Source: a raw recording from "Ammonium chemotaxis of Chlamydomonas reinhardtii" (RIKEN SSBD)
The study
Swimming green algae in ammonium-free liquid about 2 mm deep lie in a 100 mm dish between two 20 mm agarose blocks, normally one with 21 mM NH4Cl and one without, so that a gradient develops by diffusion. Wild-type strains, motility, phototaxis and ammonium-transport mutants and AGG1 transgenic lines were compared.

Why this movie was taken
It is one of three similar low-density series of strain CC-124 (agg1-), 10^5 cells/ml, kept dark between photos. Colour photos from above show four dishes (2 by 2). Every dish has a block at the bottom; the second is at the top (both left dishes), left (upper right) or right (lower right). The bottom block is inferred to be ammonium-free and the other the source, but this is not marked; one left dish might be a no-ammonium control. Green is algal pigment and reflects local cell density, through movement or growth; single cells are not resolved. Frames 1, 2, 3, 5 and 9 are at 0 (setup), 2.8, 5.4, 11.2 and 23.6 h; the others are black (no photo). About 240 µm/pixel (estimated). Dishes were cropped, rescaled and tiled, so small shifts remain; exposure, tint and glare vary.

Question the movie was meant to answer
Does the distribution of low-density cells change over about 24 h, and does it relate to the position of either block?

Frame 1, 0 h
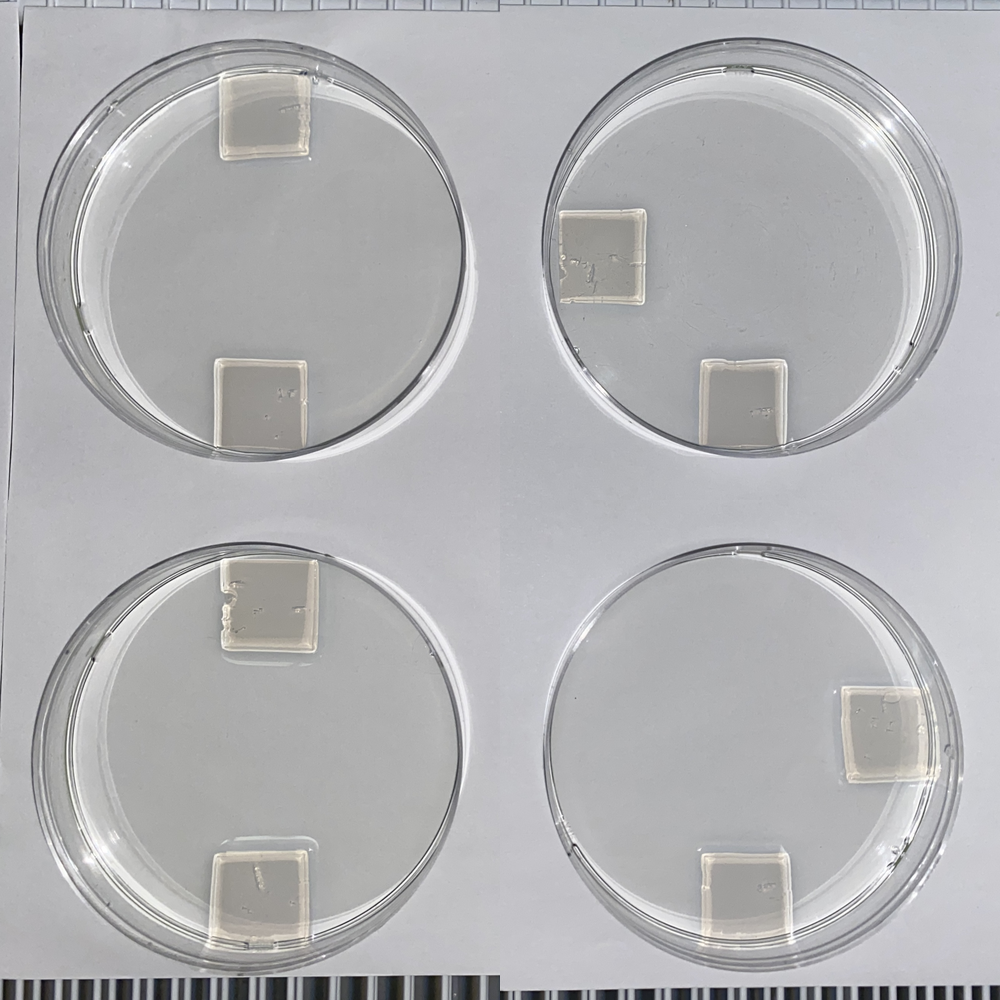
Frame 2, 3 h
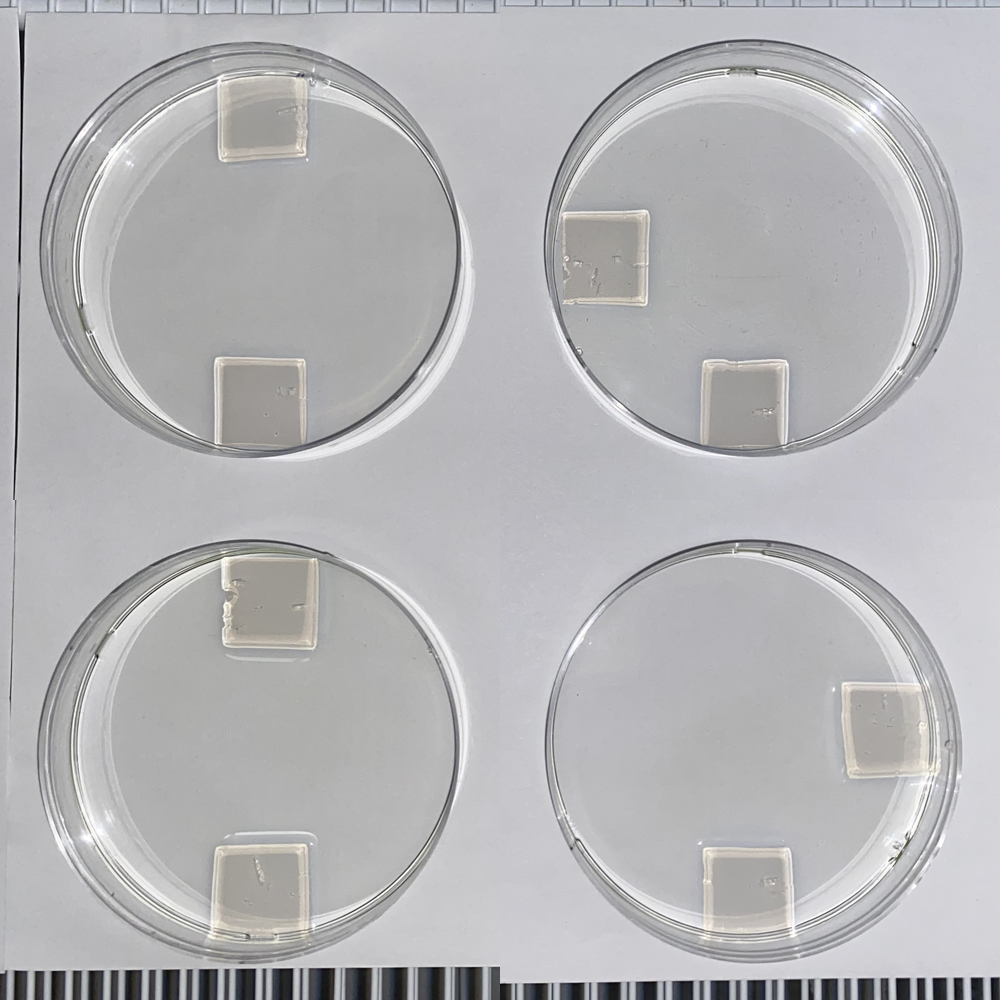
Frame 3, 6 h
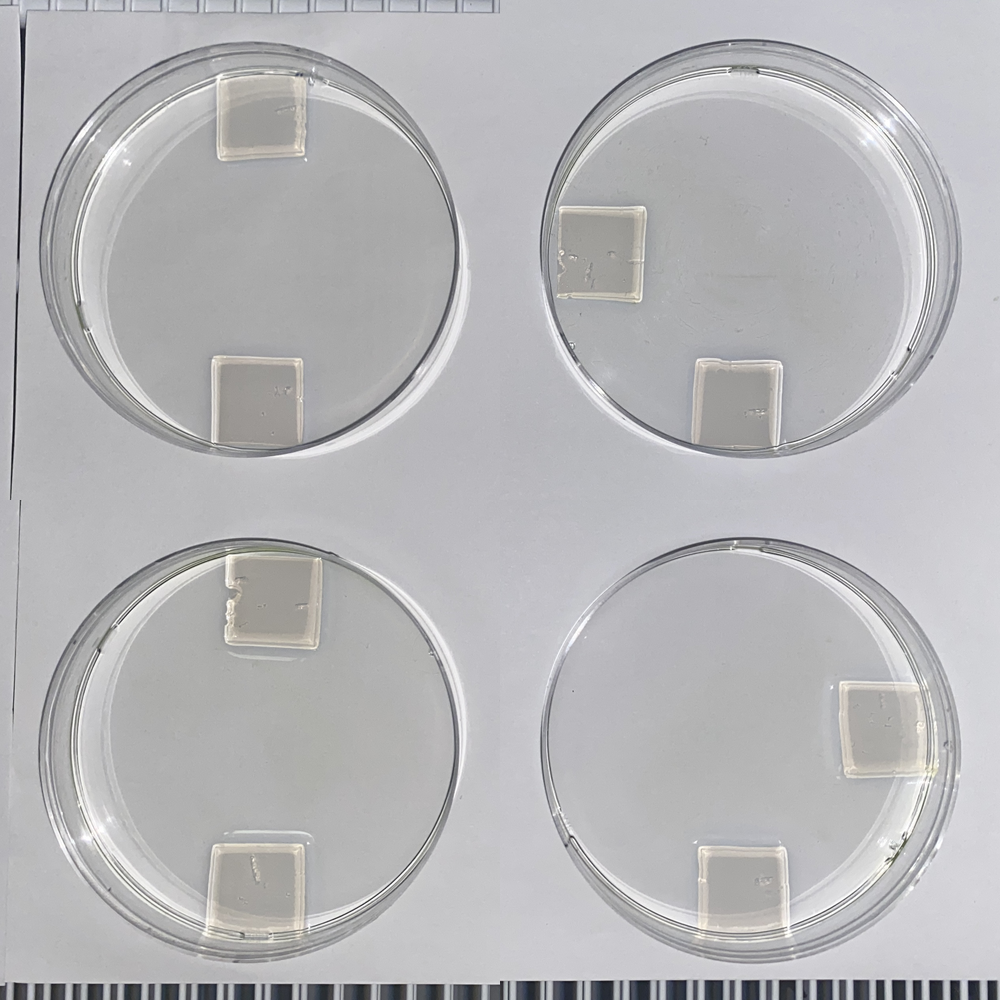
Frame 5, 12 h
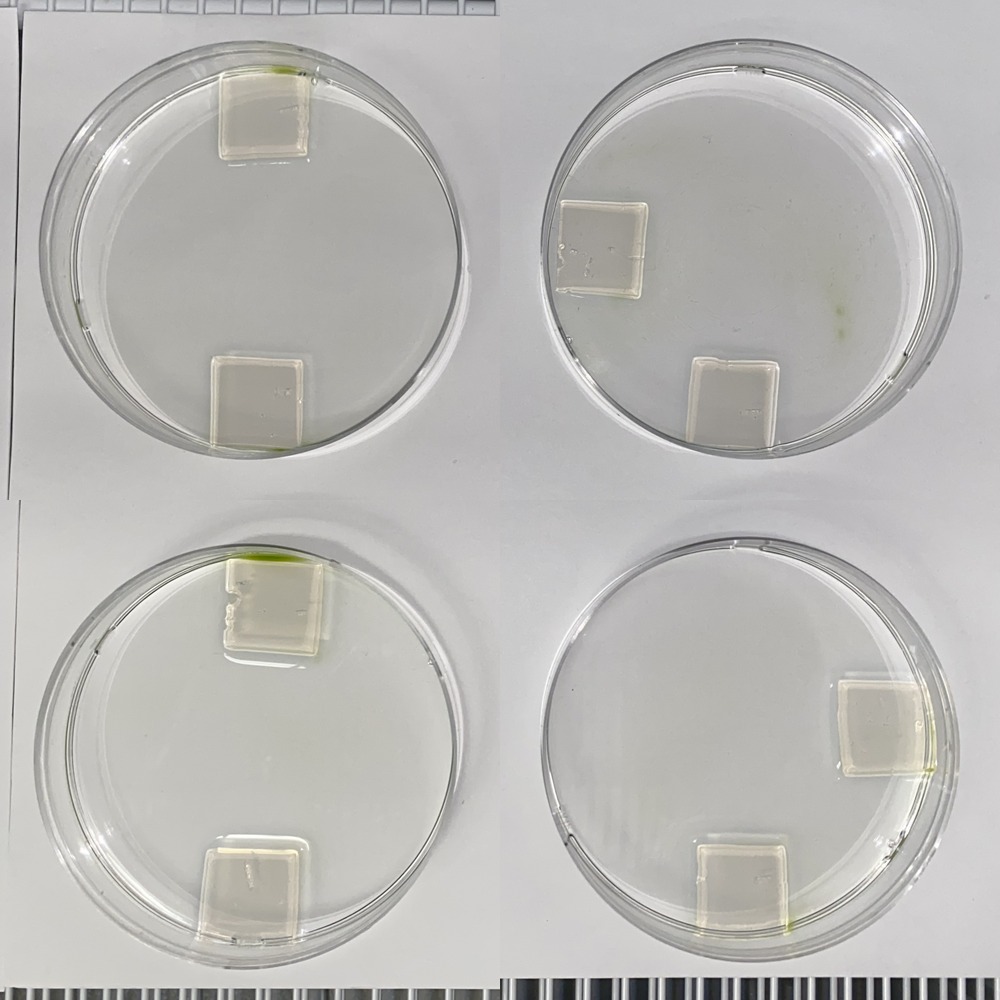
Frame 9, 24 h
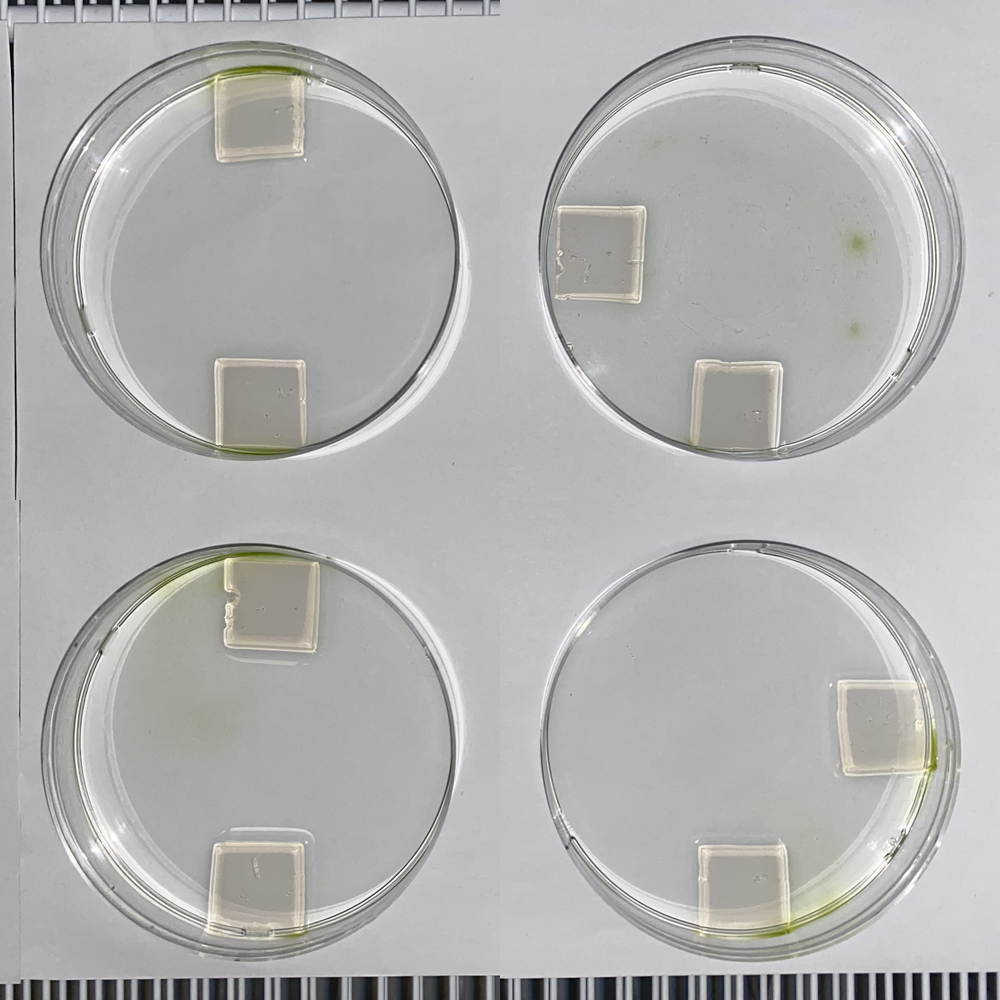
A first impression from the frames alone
The dense strip partly empties while a one-sided plume and cloud appear. Frames: the strip behind the block is dense at 12 h and somewhat paler at 24 h. By then pigment runs along the neighbouring wall on one side only, and a faint plume joins it to a diffuse cloud nearly 2 cm from the block. The cloud is on the side where the block edge is notched. Upper-left and lower-right deposits are still growing in the same interval, so the lower-left dish is out of step. Inference: cells may leave as the gradient flattens, as they adapt, or as oxygen falls in a crowded dark gap. Alternatively, a density-driven current or handling carried them out. The notch could provide a leak or an exit path.

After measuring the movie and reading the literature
Packed algae spread sideways from one agarose block
In one of twelve dishes, a dense band of swimming algae packed behind an agarose block had thinned somewhat by 24 hours, while a streak along the wall and a faint green cloud had appeared on one side; what moved, and why, could not be tested.

The tests this finding most needs cannot be run: there is no photo between 11.2 and 23.6 h, no tilt control, and no chemical reading. So the direction and cause of movement are unknown. One test I could run, whether fuller strips lose more, came out against a density threshold (Spearman 0.28, p = 0.38, 12 dishes).

What is seen: in the lower-left dish, a dense green strip between the upper block and the wall at 11.2 h is thinner at 23.6 h, mainly on its right. Green then runs along the wall to the left, and a plume leads to a diffuse cloud about 18 mm from the block. The cloud box rises from 0.0065 to 0.059 while its mirror box does not rise, and red light darkens there too.

The strip loss is modest. It is present in 25 of 25 box placements, at 10-31%, and survives gamma changes. Blue clipping at 12 h hides some mass, while the brighter exposure and the view through the rim could create part of the fall, so a projection effect is not fully excluded. The darkest red value did not become paler, and strip plus adjacent wall stayed nearly level, 368 to 359. Pigment around the block rose from 390 to 510. The dense gap thinned; the block's surroundings did not empty.

Among twelve dishes in three movies, this is the only one that lost strip pigment; ten gained and one never had a strip. Lopsided wall spread recurs elsewhere, so the notch is not needed. A blind score of open-liquid patches did not single out this dish.

Sideways redistribution with continued arrival fits best, at about 45%. Late arrival of cells is a strong rival: the authors describe open-liquid clusters moving to the source, and the new pigment exceeds the visible strip loss. Handling could have displaced one dish. Departure through adaptation or low oxygen is weakly supported, because no other strip of similar age shrank. Which block held ammonium is inferred.

The nearest paper, PMC10319813, probably shows these photos in Supplementary Fig. S9, which I could not see. Its text describes no strip thinning or plume. I found no matching report, but one dish is a lead, not a finding.

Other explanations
1. Late arrival: cloud and plume are cells still gathering or travelling to the block. About 30%. For: the paper describes cells collecting in open liquid and then moving to the source (Fig. 4 text); visible pigment in the dish more than doubled; a faint mid-dish haze at 3-12 h is gone by 24 h. Against: the haze was on the other side and near noise; the paper says collective migration was not clear in the dark; it does not explain gap loss.

2. Handling (tilt, jolt, lid removal) displaced the accumulation. About 15% alone. For: lids came off for each photo. Against: no direction shared by the four dishes, though a jolt to one dish is possible.

3. Chemotactic departure (adaptation, flattened gradient, low oxygen). About 5%. For: the paper's dye test spreads over most of the dish by 24 h. Against: 10 of 11 other source strips of similar gradient age grew and none shrank; this block's neighbourhood still gained; nothing chemical was measured.

4. Imaging artefact. About 5% for the strip loss: frame 5 is brighter, shadowed and clipped in blue, and viewing angle through the rim can change the strip's projected width. Gamma and box changes do not remove it. Rejected for wall streak and cloud.

5. Notch as leak or exit. Not supported: it is present from 0 h, and lopsided spread occurs without it. With one notched source block of this kind compared, it is not excluded.

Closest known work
Nearest paper opened: PMC10319813. Same strain, assay and density, probably the same photos. It reports open-liquid clusters moving TO the source, high variability, and a proposed bet-hedging in the dark. Left as new: only that in 1 of 12 dishes the gap strip thinned while a one-sided wall streak and plume-linked cloud appeared.
- PMC11621555 (opened at search terms only): ammonium chemotaxis in lanes; no match in the passage returned.
- PMC12806025 (not opened; abstract): bacterial bioconvection gives cell plumes. Same general idea of density-driven plumes; different organism, no attractant block.
- PMC12541401 (not opened; abstract): confined bacteria self-organise where oxygen is scarce; different organism and scale.
- PMC9586295 (not opened; abstract): an alga's accumulation near vertical walls; no chemotaxis block.

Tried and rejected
- Raw log(G/B) gave a 42% strip loss (933 -> 543), inflated where blue is clipped; replaced by bounded indices, gamma variation, chromaticity and 25 boxes.
- Liquid-minus-paper haze as a budget of dispersed cells: no consistent fall in this dish (0.022, 0.011, 0.016, 0.017, 0.022), and exposure-dependent elsewhere.
- Density threshold over 12 dishes: no support.
- Blind open-liquid maximum/asymmetry score: does not single out this dish.
- Common tilt: no shared direction.
- Literature searches on bioconvection, aerotaxis, confinement and dispersal found no match.

